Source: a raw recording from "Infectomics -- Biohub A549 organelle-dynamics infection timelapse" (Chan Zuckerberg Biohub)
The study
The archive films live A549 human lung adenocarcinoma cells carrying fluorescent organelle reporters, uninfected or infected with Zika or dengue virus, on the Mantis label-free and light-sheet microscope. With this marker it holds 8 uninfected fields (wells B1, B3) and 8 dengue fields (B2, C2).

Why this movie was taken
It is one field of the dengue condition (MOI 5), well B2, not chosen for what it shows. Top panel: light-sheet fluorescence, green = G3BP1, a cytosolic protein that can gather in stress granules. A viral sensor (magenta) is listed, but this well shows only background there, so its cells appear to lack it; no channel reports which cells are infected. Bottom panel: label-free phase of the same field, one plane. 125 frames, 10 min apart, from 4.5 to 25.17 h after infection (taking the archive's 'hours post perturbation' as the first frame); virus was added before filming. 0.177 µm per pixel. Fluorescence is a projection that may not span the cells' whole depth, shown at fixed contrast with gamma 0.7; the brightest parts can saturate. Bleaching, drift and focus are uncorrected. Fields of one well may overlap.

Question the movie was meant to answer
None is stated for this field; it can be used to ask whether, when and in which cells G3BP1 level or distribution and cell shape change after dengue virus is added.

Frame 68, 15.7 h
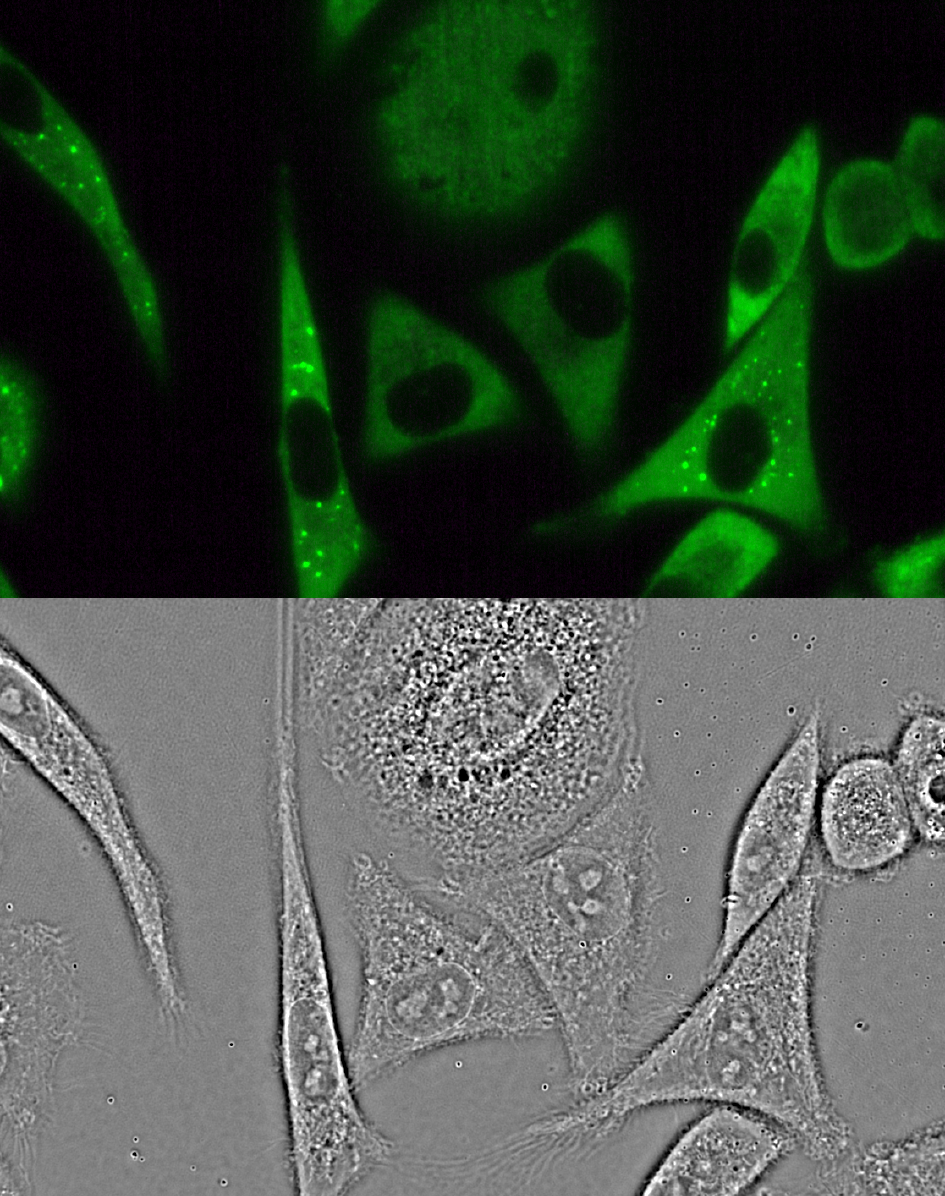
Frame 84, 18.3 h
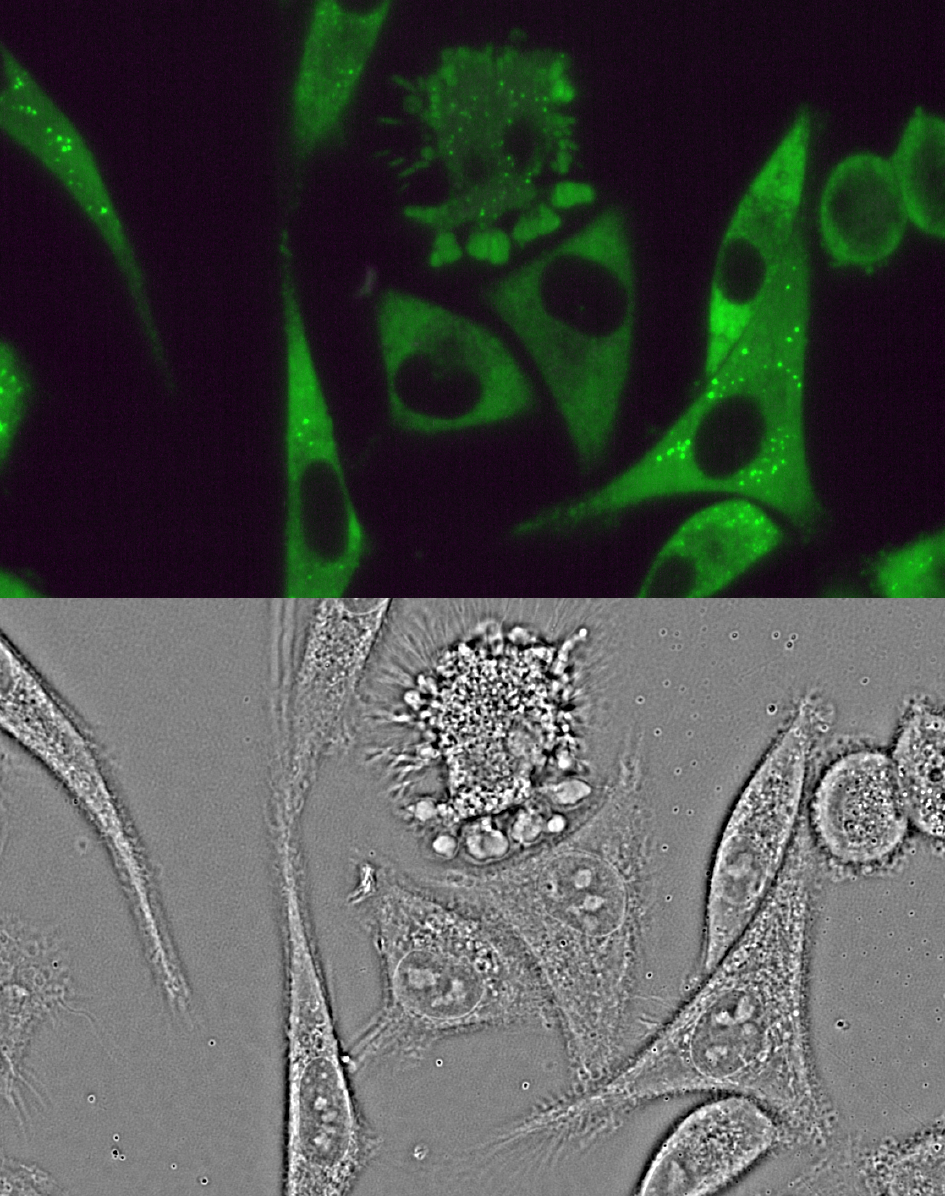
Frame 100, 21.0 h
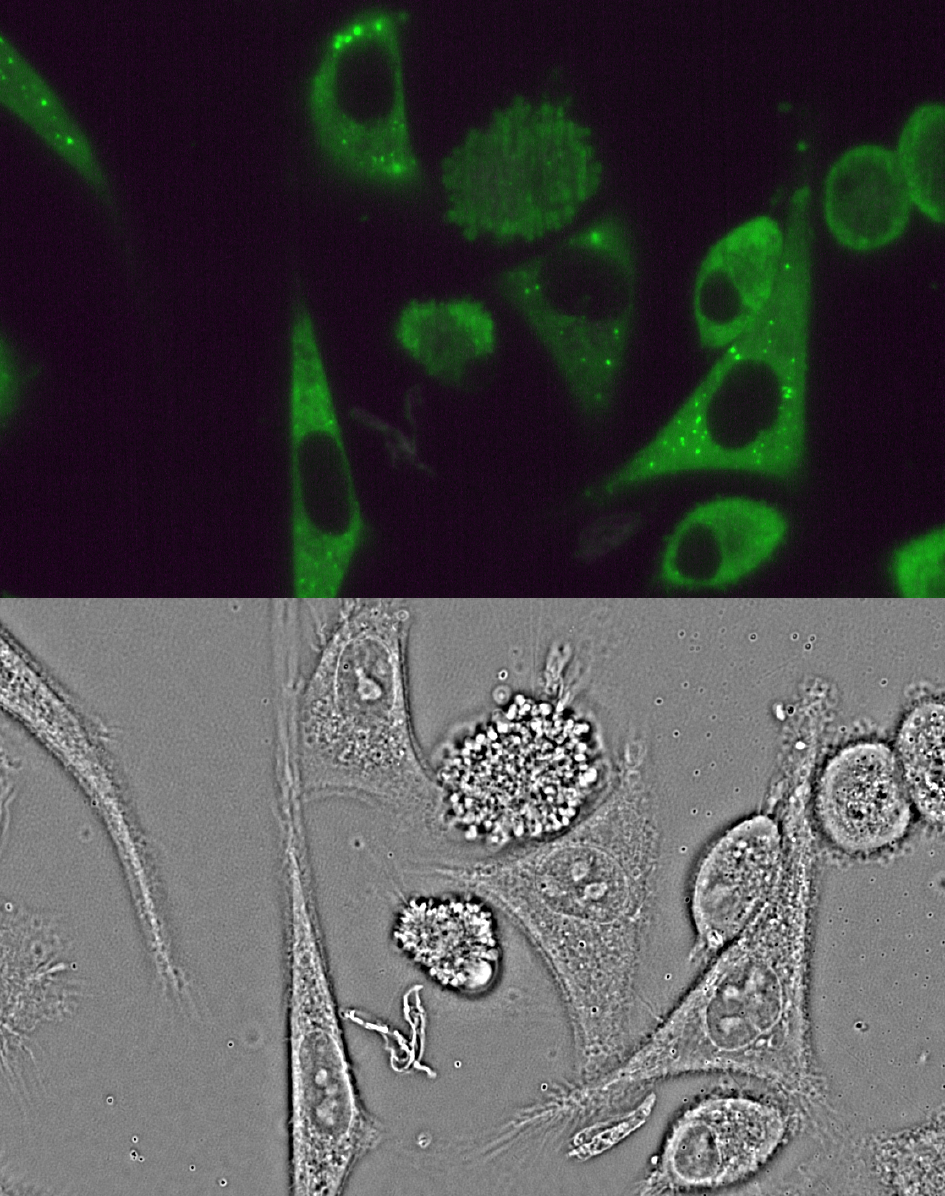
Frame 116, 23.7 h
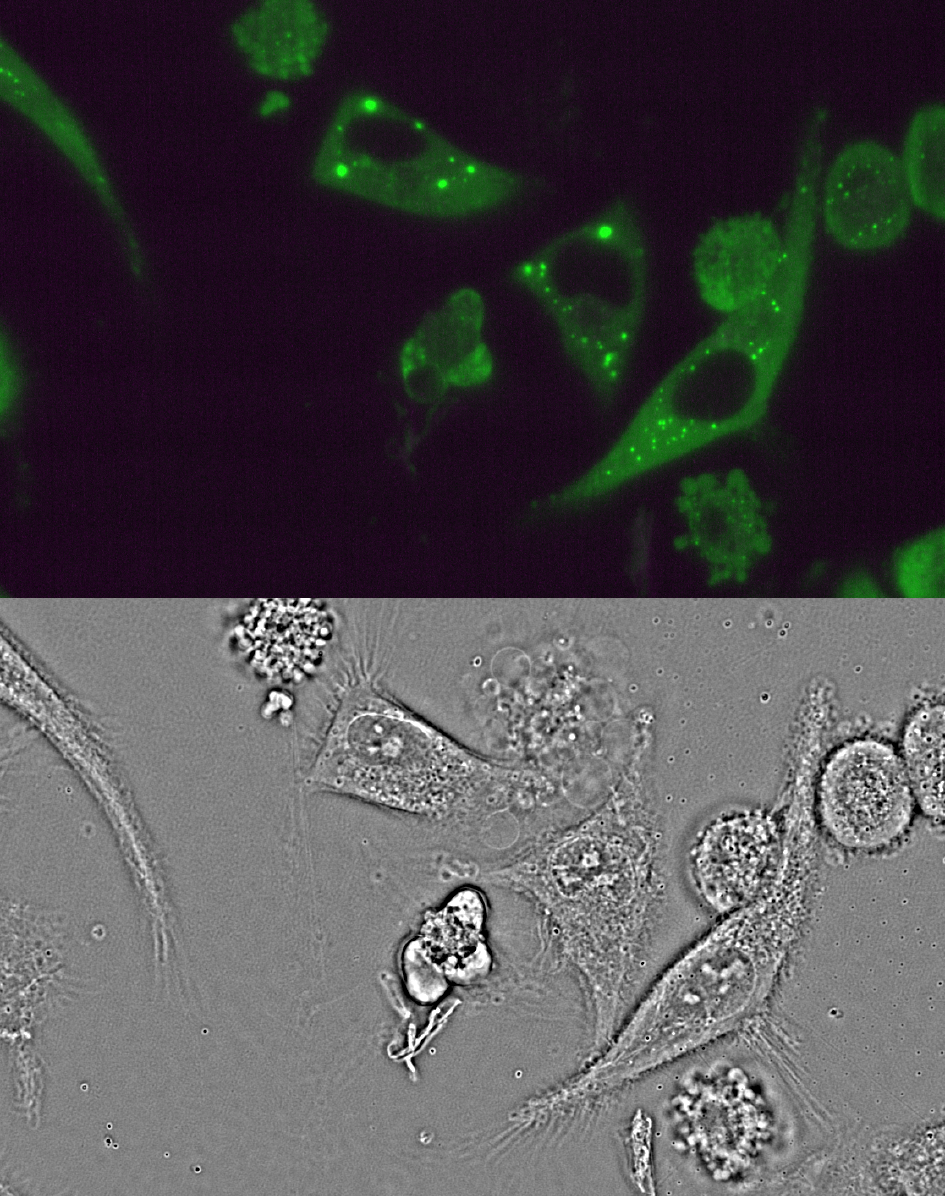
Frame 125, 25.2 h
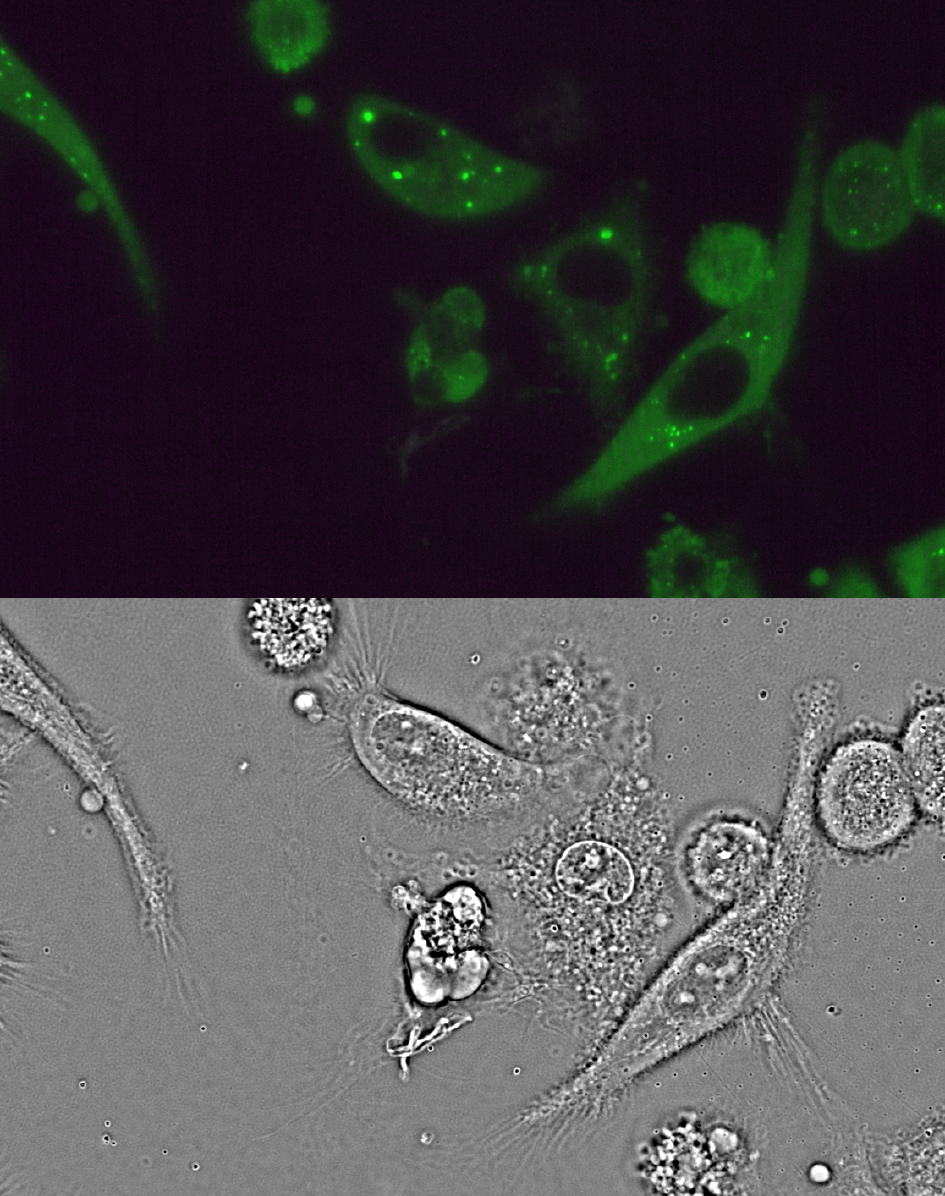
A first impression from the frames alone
Cell failures cluster within about an hour, and the right triangular cell fails one frame after the giant cell beside it ruptures. Seen: the central spindle vanishes by 22.8 h, the upper daughter rounds from 23.0 h, and the lower-edge cell blebs by 23.5 h. The giant cell empties of G3BP1 by 23.7 h, and the right triangular cell touching its remnant turns coarse and frayed by 23.8 h without rounding. Only two cells had collapsed in the preceding hours. Inference: released contents, oxidised lipids or proteases from the rupture may tip a stressed neighbour into a lytic, non-blebbing death, as in spreading ferroptosis-like death. Shared infection age or a medium change would also give clustering, and one adjacent pair may be coincidence.

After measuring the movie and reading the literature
Cell seizes up just after its neighbour bursts
In a dengue-exposed culture, one cell stopped moving inside and became coarse about ten minutes after a dying giant cell beside it burst, but only one of the five neighbours measured around two such bursts did this, so the single case does not show that death spread from cell to cell.

First, what was not tested: whether ruptures raise neighbour death across all 16 fields, and which kind of death this is. Five fields were opened, two sudden releases were measured, and the data hold no death dye, infection readout for this well or inhibitor.

The sequence itself is real, in one pair of cells. A giant A549 cell rounded and blebbed at frame 84, persisted for over five hours, and burst between frames 115 and 116, losing 78% of its G3BP1 signal and leaving balloon-like membranes. One frame later the flat triangular cell beside it, about 1.6 um away, turned coarse. Its internal texture then stopped changing: correlation between frames rose from 0.32 at 116 to 0.93 at 120, and a sharp nuclear rim followed. Death in place is inferred from this arrest. Single-plane phase shows both events, so the fluorescence projection did not create them; 10-minute sampling leaves the true lag anywhere up to 20 minutes.

Lysis is not shown for the triangular cell. It lost about 5% of its G3BP1 signal in the frame when it roughened and 22% by the end; a slow leak is possible, but a surviving, retracting cell lost 32%. It was also changing beforehand: granule area more than doubled over two hours, and phase texture near the nucleus had risen for hours.

Spread is not supported: 1 of 5 measured neighbours of two releases failed. In this field the other touching cell kept moving. In C2 none of three neighbours changed over the 22 frames after a release. No front crossed the cell, though a fast one could be missed. These counts cannot exclude a weak effect.

Several results go against coincidence. Contact and lag were tight; this was the largest freeze found in five movies; five events in seven frames has p about 0.035 under random timing, and this named pair about 0.09. Parts of the cell far from the giant changed only after the rupture. Late death was not universal: B2/001001 of the same well showed little. But any of three pairs would coincide with p about 0.36, and all these windows were chosen afterwards.

I favour independent deaths, with secondary necrosis of the giant, at about 65%. Contact-dependent ferroptotic spread (PMC11947162) and blebbing followed by ballooning lysis (PMC5216131) are known. What remains is one suggestive, unreplicated pair. The record reports none of it.

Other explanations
(1) Spread from the ruptured giant (lipid peroxide, iron or contents), about 10%. For: contact, one-frame lag, strongest freeze seen. Against: 1 of 5 neighbours, no front, earlier stress, no abrupt G3BP1 loss. Untested: ferroptosis reporter or inhibitor.
(2) Mechanical injury when the giant's membranes and fibres gave way, about 8%. For: contact, slight edge and fold changes at 116. Against: the cell stayed flat and changed all over.
(3) A shared external insult at about 23.7 h, about 10%. For: five events in 7 frames (p about 0.035). Against: several cells in the field did not change, and B2/001001 gave no freeze event.
(4) Focus, drift or display artefact, about 2%. The phase panel is one plane, not a projection, and shows both events; off-cell SD is stable and the change lasts to frame 125. The fluorescence projection may not span the cell, so giant material leaving the imaged depth could mimic some G3BP1 loss, but phase changes in the same frame. No averaging over cells was used; 10-min sampling hides the true lag (anything from near 0 to 20 min).
(5) Other causes, about 5%.

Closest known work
Nearest: PMC11947162 (opened at passages): ferroptosis started by light-driven GPX4 loss in HeLa spreads to directly adjacent cells, after a delay and with lipid peroxidation, and depends on contact. Same: a touching neighbour dies after a rupture. Differs: induced ferroptosis, population statistics, no virus. What is left as new: only one unreplicated pair in a dengue-exposed culture, with no evidence of mechanism.
PMC13440254 (opened at passages): review of local and long-range ferroptosis spread; it cites Riegman 2020 (PMC7644276, not opened), whose title says spread is independent of cell rupture.
PMC5216131 (opened at passages): caspase-3-cleaved DFNA5 carries apoptotic, including VSV-infected, cells from blebbing to ballooning and secondary necrosis. Same: the giant's blebbing, then balloon membranes and release. Differs: other cells and virus; no caspase or DFNA5 data here.
PMC11639682 (abstract only): ferroptotic trigger waves over millimetres at about 5.5 um/min. No front is resolved here; at that speed one would cross this cell within about one frame, so its absence is weak evidence.
PMC5618009 (abstract only): flavivirus infection and apoptosis, a review. PMC13346785 (abstract only): lipid peroxidation and orthoflavivirus infection; the part shown does not describe spread of death.

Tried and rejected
An abrupt-loss detector found the giant at 116 but also flagged migration and mitosis, so its counts were not used. A phase-roughening detector found the triangular cell at 117 and many other changes, likewise not counted. A first freeze detector returned nothing, probably timing out; a lighter one, frames 50-125 only, found the triangular cell at 116-119 with area up to 658, against at most 203 elsewhere. Its smaller hits include dead bodies and were only partly checked, so the number of releases may be undercounted. A front moving away from the giant was not found, but 10-min sampling could miss a fast one. Uninfected field B1/000001 had one blebbing death at frames 92-95; the neighbours in view persisted to 125 by eye, not measured, so it is left out of the 1-of-5 count.

